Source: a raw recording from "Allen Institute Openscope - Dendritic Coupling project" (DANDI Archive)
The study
Awake, head-fixed mice, free to run on a wheel, watch Gabor-patch sequences and natural movies, whose learned patterns are violated in later sessions. A two-photon mesoscope records two depths of visual cortex at once, to test whether coupling between distal apical dendrites and cell bodies depends on how well visual input matches predictions.

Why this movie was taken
It is one of many recordings, not chosen for what it shows. Female mouse 647715 (Rbp4-Cre;Camk2a-tTA;Ai93, 148 days), anteromedial visual area; GCaMP6f in layer 5 pyramidal neurons brightens as calcium rises with activity. Left panel: nominal depth 1 µm, aimed at apical dendrites. Right panel: 348 µm, aimed at cell bodies. Blank screen 0 to 9.9 s, then regular 'rotate' Gabor sequences to 50.1 s (four 0.3 s images plus 0.3 s blank, every 1.5 s), with no violations. Running speed was 11 to 14 cm/s throughout (2.5 s means). Excerpt of 160 frames, each averaging 3 raw frames taken at 9.5 Hz (about 0.3 s), so faster changes are blurred. Motion-corrected and denoised by the authors; fixed contrast set separately per panel, gamma 0.7. Bright cells can ghost at the same spot in the other panel. Scale not recorded; the picture may be rotated or mirrored.

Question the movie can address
Does activity in either plane differ between blank screen and Gabor sequences, and are changes in the two planes related in time?

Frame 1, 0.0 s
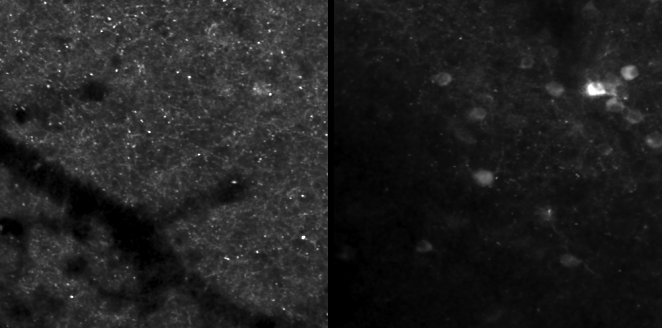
Layer 5 pyramidal neurons of the anteromedial visual area are being sampled at both ends. Their cell bodies lie deep, and each sends an apical dendrite up to a tuft near the pia. In cortex generally, basal and perisomatic synapses carry much of the feedforward drive, while tufts receive long-range feedback. Tuft input can trigger dendritic calcium spikes that promote bursting, and somatic spikes can travel back up. The experiment asks whether this coupling changes when learned visual sequences are obeyed or violated; here only blank screen, then regular Gabor sequences, will be shown.

At the start the screen is blank but the mouse is running, so this is not a resting cortex. In the superficial plane, GCaMP6f fills a dense mesh of fine processes and bright puncta, probably tuft branches cut in cross-section and perhaps some axons; an unlabelled branching blood vessel interrupts it. In the deep plane, a dozen or so somata are visible, several as rings because the indicator is largely excluded from the nucleus. One soma in a small cluster far outshines its neighbours, suggesting high calcium from recent firing, although strong expression or an unhealthy, indicator-filled cell could look the same in one frame. No tuft can be assigned to a soma.

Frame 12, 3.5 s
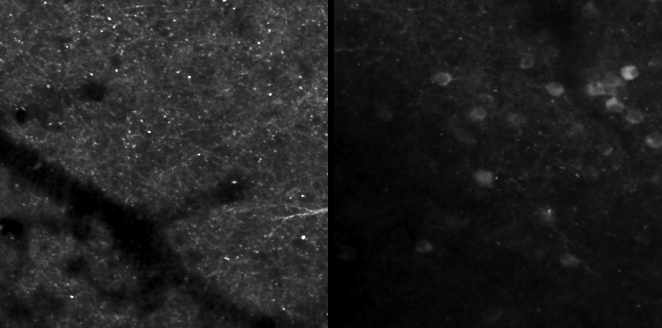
The very bright soma was in the tail of a calcium transient. It dims steepest over the first second or so and by about 2.8 s matches its clustered neighbours, which hold nearly steady. This rules out the earlier worry about an unhealthy or simply over-expressing cell: calcium was being pumped out and buffered after a probable burst that began before the recording. A faint patch at the matching superficial spot disappears with it, most likely a ghost of this soma rather than its tuft. Two short superficial processes, lit at 0.0 s in places with no bright soma beneath, drop within 0.3 s. They could be tuft branches of the same cell, clearing faster than the thick soma, but one shared decline cannot show it. Away from the cluster, the central soma fires briefly at 0.3 s and has largely faded by 1.6 s.

In the superficial plane, a few short processes brighten briefly around 1.9 s, and by 3.5 s a branching process has lit up along its visible length. Such continuous filling fits a dendritic calcium spike or back-propagating somatic spikes, though an active axon is possible. One dim soma also becomes visible deep at 3.5 s, but nothing links the two. With the screen blank, these sparse events reflect ongoing activity, perhaps running-related.

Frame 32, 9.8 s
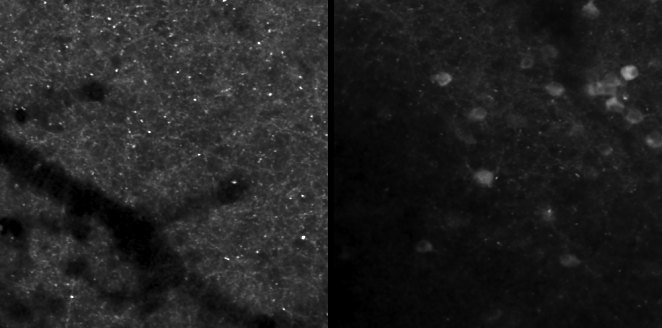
The branch that lit up at 3.5 s was reporting a brief calcium event. It is still bright at 3.8 s, only a faint trace by 4.1 to 4.4 s, and by 5.7 s it has sunk back into the mesh. A fall within about a second is in the range of GCaMP6f's own decay after a short burst, so it does not separate a dendritic spike from back-propagating spikes or an active axon. No comparable filling of a long process follows in the superficial plane.

The somata, by contrast, become active, first one by one. An outlying soma fires at 5.0 s, to more than twice its resting level, one at the field's edge rises modestly at 6.0 s, the central soma brightens at 7.6 s, and a normally faint soma near the vessel shadow jumps about fivefold at 8.2 s. Then the central, outlying and edge somata peak together at 9.5 s and are already dimming by 9.8 s. Because this shared rise comes before the first Gabor, it belongs to ongoing activity, perhaps a brief common input or a change in arousal. None of these somatic events has a clear superficial partner, though the tufts may lie outside the imaged plane or receive too few spikes to fill.

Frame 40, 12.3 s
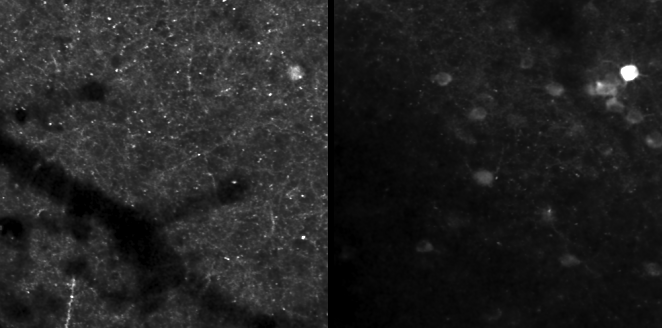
With the Gabor sequences begun, the superficial plane becomes busier, as several processes fire separately rather than together. By 10.7 s a beaded process on the far side of the vessel, a branching one and a short straight one elsewhere have lit up; the branching one fades by 11.3 s, when another process flashes. The beaded process fires again, more strongly, by 12.0 s and stays lit. Visual or feedback drive to the tufts could explain this, since running speed is steady, but one onset cannot exclude spontaneous activity.

The somata respond more sparsely. The central soma dims, then brightens from 11.3 s to a peak at 11.7 s, with the outlying soma beside it in time, and both fade. The soma at the cluster's edge rises steeply between 11.7 and 12.3 s, suggesting a burst that starts roughly half a second into the second sequence. It is not the cell that was active at the start: that one lies on the cluster's other side and stays dim. A third, overlapping cell of the cluster joins at 12.3 s. The round superficial patch rising with the edge soma at the matching spot is almost certainly its ghost, so it is not evidence of soma–tuft coupling.

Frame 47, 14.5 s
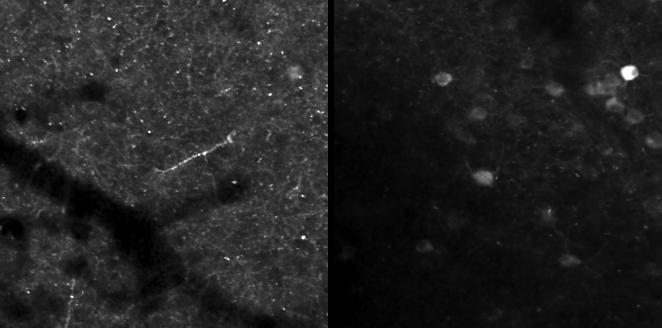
The brightest soma fires a second burst before the calcium from the first has cleared. It decays from 12.3 to 13.2 s, then climbs at 13.6 s and is saturated by 13.9 s, and its unsaturated ghost dips and recovers with it. Both rises begin about 0.6 s into a sequence, so the cell may be responding to a particular image, though two cycles cannot rule out chance. A thin, bent superficial process far from the ghost, faint at 12.3 s, brightens at 13.6 to 13.9 s with the soma. Nothing bright lies beneath it, so it is not a ghost and is a possible tuft branch of this cell. The clustered neighbour simply fades.

The central soma begins rising at 13.9 s and stays bright, a small superficial spot elsewhere lighting with it, and the outlying soma joins at 14.5 s. Superficially, the beaded process clears much of its calcium while a different oblique process, barely visible before, fills along its length at 14.2 s and brightens further by 14.5 s. It lies roughly above the central soma and follows it, which would fit back-propagating spikes. But this soma's earlier events had no such partner, so their kinship is only a guess; local dendritic spikes or axonal activity remain possible.

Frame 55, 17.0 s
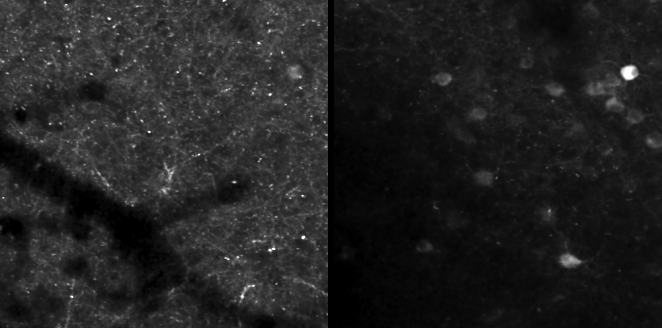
The brightest soma bursts in two more successive sequences. Its deep signal is clipped, so it seems merely to stay bright, but its unsaturated ghost peaks at 14.8 s, falls by about half to 15.8 s, and peaks again at 16.4 s. These rises begin about 0.4 and 0.2 s after expected sequence onsets, early like the previous two, which strengthens the idea that it follows the images. The bent superficial process brightens at both peaks, supporting its kinship with this soma.

The oblique process loses most of its calcium between 14.5 and 14.8 s, while the central soma stays bright and dims only by 15.4 s. Thin processes can clear calcium faster than a soma because they have more membrane per volume, so this mismatch neither confirms nor excludes their kinship. The beaded process refills at 14.8 s.

A lower soma, dim through 16.1 s, brightens at 16.7 s and strongly by 17.0 s, with a short process beside it lit, probably a proximal dendrite. A branching superficial process appears faintly and then brightens over the same frames, and others light at 17.0 s, one of them nearer this soma's position. This could be soma–tuft coupling, but one coincidence cannot show kinship or which end fired first.

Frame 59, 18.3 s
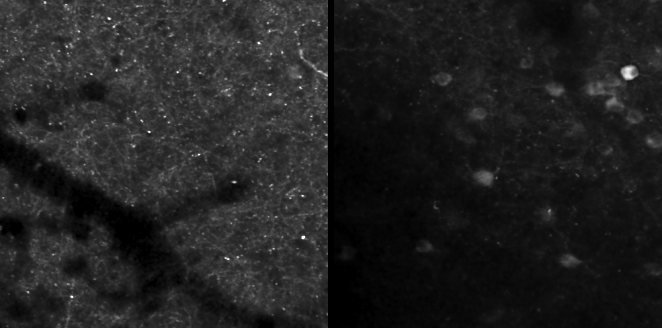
A group of superficial processes clears its calcium in step, alongside the lower soma that lit up with them. The branching process, the short curved one and a third near the edge all drop sharply between 17.0 and 17.3 s and merge into the mesh by 17.7 s. The soma has its steepest fall in the same step, then dims slowly. Having both peaked and fallen together, these processes could be branches of one tuft, perhaps belonging to that soma. This strengthens the coupling idea, but separate neurons sharing a brief input would look alike, and 0.3 s averaging hides which end led.

The central soma instead rises gradually from 17.3 s and is clearly brighter by 18.3 s, probably adding spikes faster than calcium clears. Meanwhile, a long superficial process appears at 18.0 s and brightens along its length by 18.3 s. It passes beside the brightest soma's ghost but brightens as both ghost and soma fade, so it is probably not driven by that cell. Its overlap with the central soma's rise may be chance.

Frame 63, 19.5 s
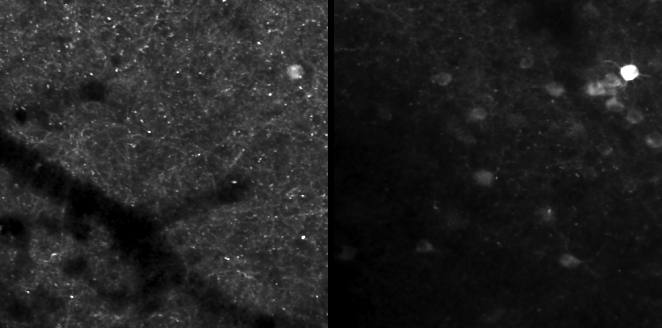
Activity moves through the cluster of somata as neighbouring cells fire at separate moments. The soma on the cluster's far side from the brightest cell, the one active at the start, rises at 18.6 s, peaks at 18.9 s and declines by 19.5 s, while overlapping neighbours brighten around 19.2 to 19.5 s. Two short superficial processes flash at 18.6 and 18.9 s, the same two that were lit with this cell at 0.0 s. They peak no later than the soma and clear sooner. A repeated pairing, well away from the soma's ghost, makes them plausible tuft branches of that cell.

The brightest soma holds steady through 19.2 s, then jumps at 19.5 s, with thin proximal dendrites now visible around it. Such a steep rise probably reports a burst, with calcium also entering the dendrites. It comes about 0.6 s into a sequence, near its usual phase, although the cell skipped the sequence before. The bent superficial process fills strongly in the same frame, continuous with a longer chain, again as a tuft branch of this cell would. The round patch is only its ghost. The long process beside that ghost has mostly cleared by 18.9 s and stays dark during the new burst, evidence against its kinship with that soma. The central soma fades gradually.

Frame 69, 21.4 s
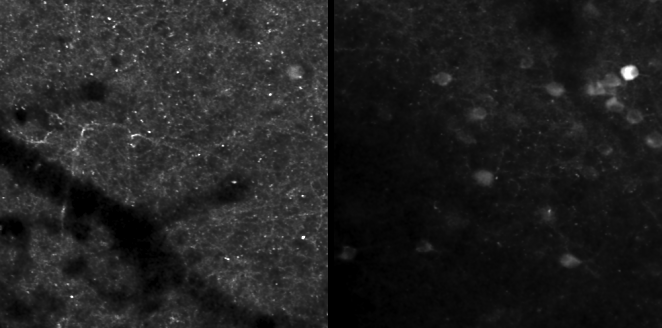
Several somata fire together while the superficial plane is quiet, and then a branched superficial arbor lights up with no matching somatic rise. First the bent process and its chain, still lit at 19.9 s as the brightest soma's ghost peaks, go dark by 20.2 s. The central and lower somata then begin to brighten at 20.2 s, peak at 20.5 s with the outlying soma rising more weakly, and largely fade by 21.1 s, which suggests brief shared drive. Their rise starts around the expected onset of a new sequence, probably too early to be a response to its first image. No long superficial process brightens at that peak, which weakens the lower soma's proposed tuft link, although a few spikes may not load a tuft detectably.

Between 21.1 and 21.4 s, several branches light up together beside the vessel, with another segment across it. Such synchronous filling suggests one tuft, through a dendritic spike or back-propagating spikes from a parent outside the deep field, though axons remain possible.

The brightest soma dips at 20.5 s, recovers at 20.8 s and then declines. This smaller burst again starts about 0.4 s into its sequence, but the bent process barely responds, so weaker firing may fail to fill it.

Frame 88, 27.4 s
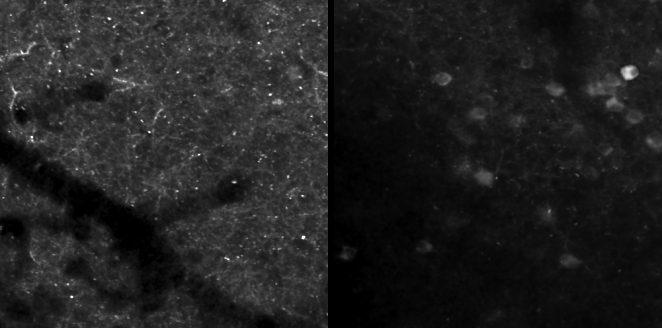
The arbor beside the vessel completes a large calcium event, and the brightest soma then bursts twice, its probable branch following the first burst clearly. The arbor brightens further to a peak at 21.7 s, still fills its segment across the vessel at 22.1 s, and is only a trace by 22.4 s. No soma rises with it, so its parent probably lies out of view. At 23.0 s a curved process at the field's edge and a long oblique one fill together; both have largely cleared by 23.6 to 24.0 s.

The brightest soma rises at 24.0 s, peaks at 24.3 s by its unclipped ghost, decays, and rises again at 25.2 to 25.5 s. These bursts start about 0.6 and 0.3 s into successive sequences, the phase of its earlier ones. The bent process fills at 24.0 to 24.3 s but only faintly at 25.5 s. The outlying soma fires a burst at 24.3 s, to about four times its resting level. The central soma is bright at 26.5 s, with its small superficial spot, probably too near sequence onset to be answering the first image.

At 27.1 to 27.4 s, several separated superficial processes fill together, and two faint, blurred bodies appear deep, probably somata just out of focus. Shared drive to several tufts, or one wide tuft, could explain this. It comes about 1.0 s into a sequence, as at 21.4 s, but similar phases were often quiet, so this plane's visual locking remains unproven.

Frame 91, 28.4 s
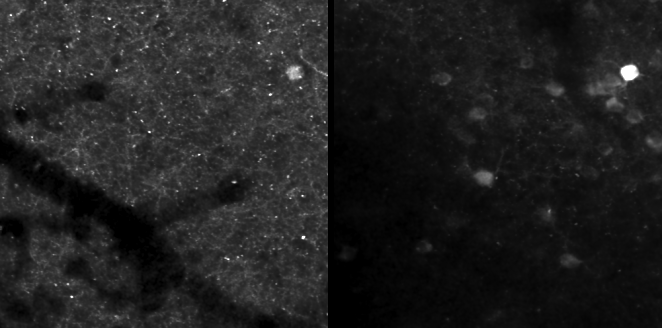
A group of superficial processes clears its calcium together, then two somata fire one after the other, each with a superficial partner seen before. The processes lit at 27.4 s drop sharply by 27.7 s and have nearly vanished by 28.1 s. The two blurred deep bodies fade over the same frames, and the outlying soma dims too. This fits a brief input shared across several neurons and both depths, although the blurred bodies could be the parents of some of these processes.

The central soma jumps at 28.1 s and is already dimming at 28.4 s, suggesting a short burst. The small superficial spot that lit with it at 13.9 and 26.5 s does so again, so it may be a cross-section of this cell's tuft. As at 20.5 and 26.5 s, the soma is bright around an expected sequence onset, so a late response to the previous sequence or anticipation is possible, but it also fired during blank screen.

The brightest soma then bursts at 28.4 s, about 0.5 s into the sequence, its ghost rising with it, and the bent process fills once more. A different process beside the ghost also relights in this frame. However, it was lit at 27.4 s without that soma rising, so its own kinship remains doubtful.

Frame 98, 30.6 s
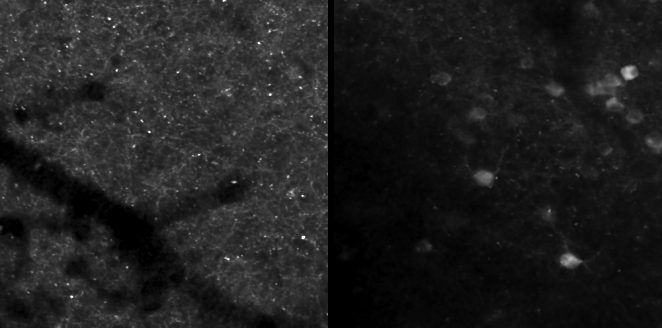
The brightest soma is clearing calcium after its burst, while the lower soma starts a new one. The former stays saturated through 28.7 s, then falls most quickly to 29.6 s and more slowly afterwards, with its ghost fading alongside. The bent process halves by 28.7 s and is dark by 29.0 s, well before the soma has cleared, as expected of a thin branch with more membrane per volume. The process beside the ghost goes dark by 29.0 s too, but its kinship remains open. No burst follows in the next sequence, so any visual response skips cycles.

At 29.3 to 29.6 s other superficial processes near the field's edge flash and fade without a clear somatic match. A short process beside the vessel's side branch is then lit at 29.9 and 30.3 s. The lower soma jumps at 30.3 s and is brighter still at 30.6 s, its proximal dendrites filled, by which time that process has faded. Dendritic input preceding somatic firing is possible, but they may belong to different cells.

The central soma brightens again alongside the lower soma at 30.6 s, as the two did around 20.5 s. This hints at shared drive, but the pair do not fire together every cycle.

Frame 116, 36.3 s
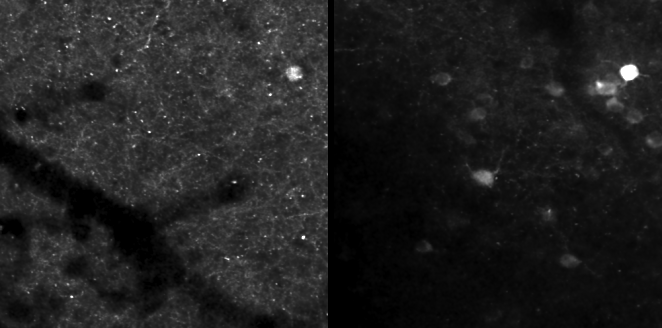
The lower and central somata keep firing while the brightest soma rests, until several neurons fire within the same second. The lower soma bursts again at 31.5 to 31.8 s, higher than at 30.6 s, and at 33.1 s, before its main decline by 34.4 s. At 33.7 to 34.0 s the group of superficial processes that lit together at 27.4 s fills again, more weakly, and the same blurred deep body beside the central soma brightens with it. This repeated pairing makes that out-of-focus cell a candidate parent. The central soma also bursts at 34.0 s, but did not at 27.4 s, which argues against it.

The brightest soma decays to baseline and stays silent through several sequences until 35.6 s. It then rises steeply at 35.9 s, about 0.5 s into a sequence, and saturates by 36.3 s; the bent process fills strongly over the same two frames, supporting their kinship. An overlapping cell of the cluster joins at 36.3 s, with an intense spot at one edge that may be a proximal dendrite. The central soma brightens too, its dendrite more filled and its superficial spot lit. This suggests shared drive.

Elsewhere, a branching process near the field's edge is lit at 32.2 to 32.5 s, the beaded one follows at 32.8 s, and the process active at 3.5 s fills again at 35.3 to 35.6 s and has cleared by 35.9 s, with no clear somatic match.

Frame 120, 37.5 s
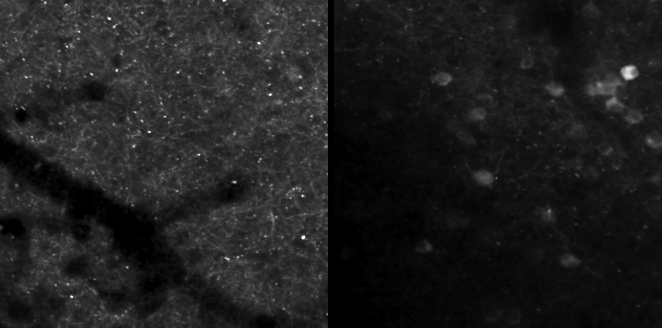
The neurons that fired together are now clearing calcium, while the outlying soma takes a brief turn. The brightest soma is still nearly saturated at 36.6 s, but its ghost has already dropped sharply, so its calcium was falling before the clipped deep signal could show it; the dimmer nucleus emerges as the cytoplasm fades. The overlapping cluster cell and its intense edge spot peak at 36.6 s and fall sharply by 36.9 s, whereas the central soma and its dendrite dim more gradually. This shared decline suggests the common drive was brief.

The bent process drops with the ghost by 36.6 s and is nearly dark by 36.9 s, matching the brightest soma at both the start and the end of this burst. Short segments close to the ghost instead stay lit at 36.6 s, with the overlapping cluster cell, and could belong to that cell.

The outlying soma jumps at 36.9 s, then fades by 37.5 s, consistent with a short burst. It peaks around an expected sequence onset, probably too early to answer the first image. No clear tuft event matches it; a short process brightens near the field's edge only at 37.5 s, after that soma has dimmed.

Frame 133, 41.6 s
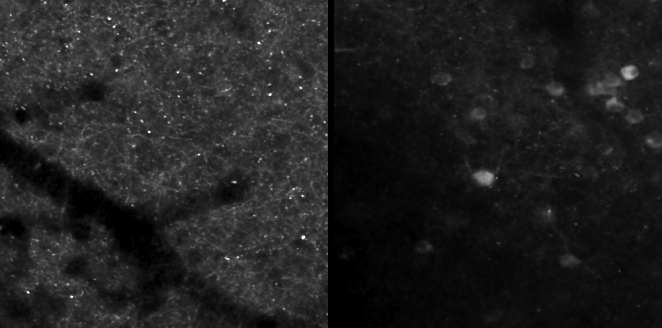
The central soma fires its strongest burst so far, and several superficial branches fill with it. It rises at 39.1 s and peaks at 39.4 s at about three and a half times its resting level, its proximal dendrites filled. In the same frames a branching process and several short segments scattered across the superficial plane brighten, including the small spot that lit with this soma at 13.9, 28.1 and 36.3 s. Repeated pairing at a place far from its ghost supports some of these being its tuft, cut in cross-section. A thick, curving process at the field's edge behaves differently: it rises at 39.4 s and peaks at 39.7 s, when the soma is already dimming, so it may belong to another cell. The brightest soma, whose ghost lies close to that process, does not rise.

The superficial processes are dark again by 40.3 s, while the soma dims gradually to 41.0 s. By 41.6 s it has brightened again. The small spot relights with it, but the branching process does not, so the smaller burst either failed to fill that branch or the branch is not its own.

The first rise comes about 0.7 s into a sequence and the second near an expected onset, so the soma's timing within the sequence is not fixed.

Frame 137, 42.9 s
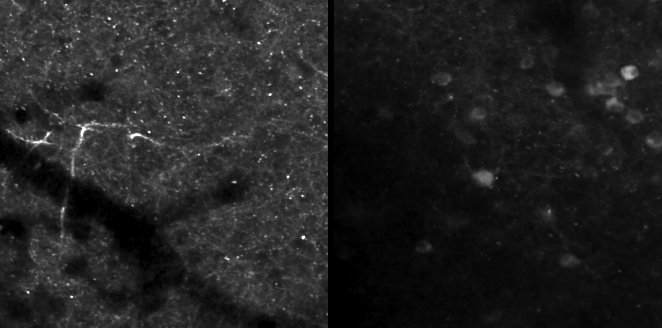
The superficial arbor beside the vessel fires again as a unit, and again no deep soma matches it. Its separated segments brighten together at 42.6 s and intensify by 42.9 s, including a process that continues across the vessel: the same set that filled at 21.4 to 21.7 s. The gaps between them are probably where branches leave the thin imaging plane. Recurrence as a set makes one tuft more likely than neurons sharing a chance input, in a dendritic calcium spike or receiving back-propagated spikes. The central soma dims to 42.6 s and then brightens modestly at 42.9 s, but it was flat at 21.7 s, which argues against it as parent; the parent is probably outside the deep field. In V1, almost all tuft events are seen in the soma too [PMC6974354].

Other processes fire just before. At 42.2 s the branching process near the vessel's side branch and the short curved one near the field's edge light together, as they did at 17.0 s. The lower soma, which fired with them then, stays silent now, so it is probably not their parent. Both fade by 42.6 s, when other processes flash. This staggered order suggests several neurons rather than one wide tuft. The activity falls about 0.8 to 1.5 s into the sequence, overlapping the late phase seen at 21.4 and 27.4 s, but many cycles lacked it, so visual locking remains unproven.

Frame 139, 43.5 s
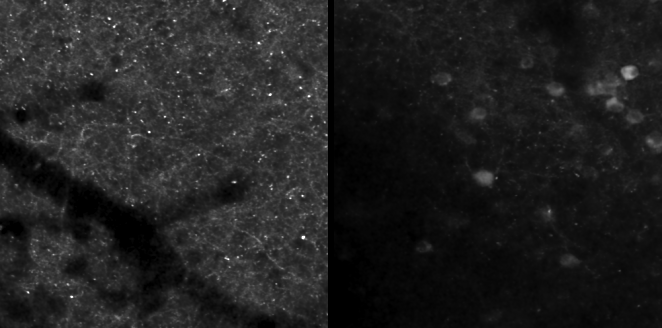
The active superficial arbor is now clearing its calcium as one unit, with no sign of a second event. Its separated segments, including the one across the vessel, dim together by 43.2 s and are only faint traces by 43.5 s, the same course as after its 21.7 s peak. Having risen and fallen in step twice, they are more likely branches of a single tuft, although neurons sharing a brief input remain possible. A fall this fast is close to GCaMP6f's own decay, so calcium entry probably stopped around 42.9 s; the decay cannot tell a dendritic spike from back-propagated spikes.

Most somata barely change. The central soma reaches a small peak at 43.2 s and fades by 43.5 s, just after the arbor, but no such rise followed the arbor's first event, so this is probably coincidence and the parent still seems to lie outside the deep field.

Elsewhere, a thin process beyond the vessel's side branch fills at 43.2 s and is already fading at 43.5 s, a small separate event without a somatic partner. It comes about 0.3 s after expected sequence onset, but once is too few to call it visual.

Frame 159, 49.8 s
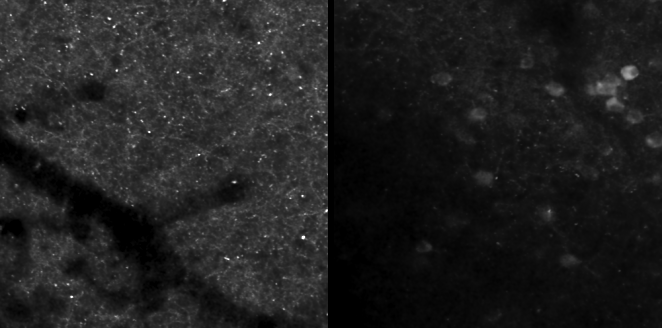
The deep neurons fire in turn, and the brightest soma's burst is again shared by its probable tuft branch. An overlapping cluster cell brightens modestly at 44.4 s, with a short process lit beside the vessel. The brightest soma jumps at 44.8 s, about 0.4 s into a sequence, is saturated at 44.8 to 45.1 s with its ghost, and is declining by 45.7 s. The bent superficial process fills at 44.8 to 45.1 s and is almost dark by 45.4 s. It has now done so in nine of this soma's eleven bursts, far from the ghost, so the pair are probably one neuron. The next three sequences evoke nothing from this cell.

At 46.7 to 47.0 s a long, straight process fills elsewhere, and the branching process at the field's edge, active at 3.5 and 35.3 s, lights again at 47.0 s, without a somatic match.

The overlapping cluster cell fires much harder at 48.5 s, about 1.1 s into a sequence, and has largely cleared by 49.8 s. The short segments near the brightest soma's ghost that lit with this cell at 36.3 to 36.6 s light again, although the brightest soma is now quiet, so they may be its own tuft. The rest of the superficial plane is nearly silent. The central soma simply fades.

Superficial events seem more frequent during Gabors than blank screen, but the blank was short. The brightest soma is different: all its bursts came during Gabors, and each began within the first 0.7 s of a sequence.

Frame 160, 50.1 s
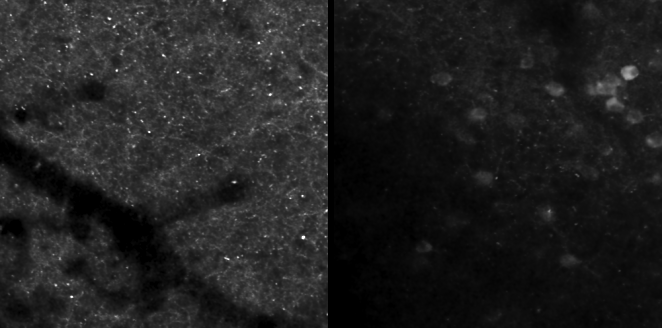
A few superficial processes begin to take up calcium while the somata show no matching rise. Near the field's edge, around the brightest soma's ghost, at least two thin processes barely visible at 49.8 s fill along part of their length by 50.1 s, with fainter segments brightening nearby. Their joint rise fits branches of one tuft or several neurons sharing input, with modest calcium entry compared with the stronger arbor events. Axons remain possible, and the recording ends before we can see whether the signal grows or clears.

The ghost itself hardly changes, the brightest soma does not clearly rise and its bent branch stays dark, so proximity gives no kinship. The overlapping cluster cell continues to lose calcium slowly after its 48.5 s burst, making a new burst there an unlikely source. This rise comes about 1.2 s into the sequence, another late-phase superficial event, but such events were absent from too many cycles to establish visual locking.

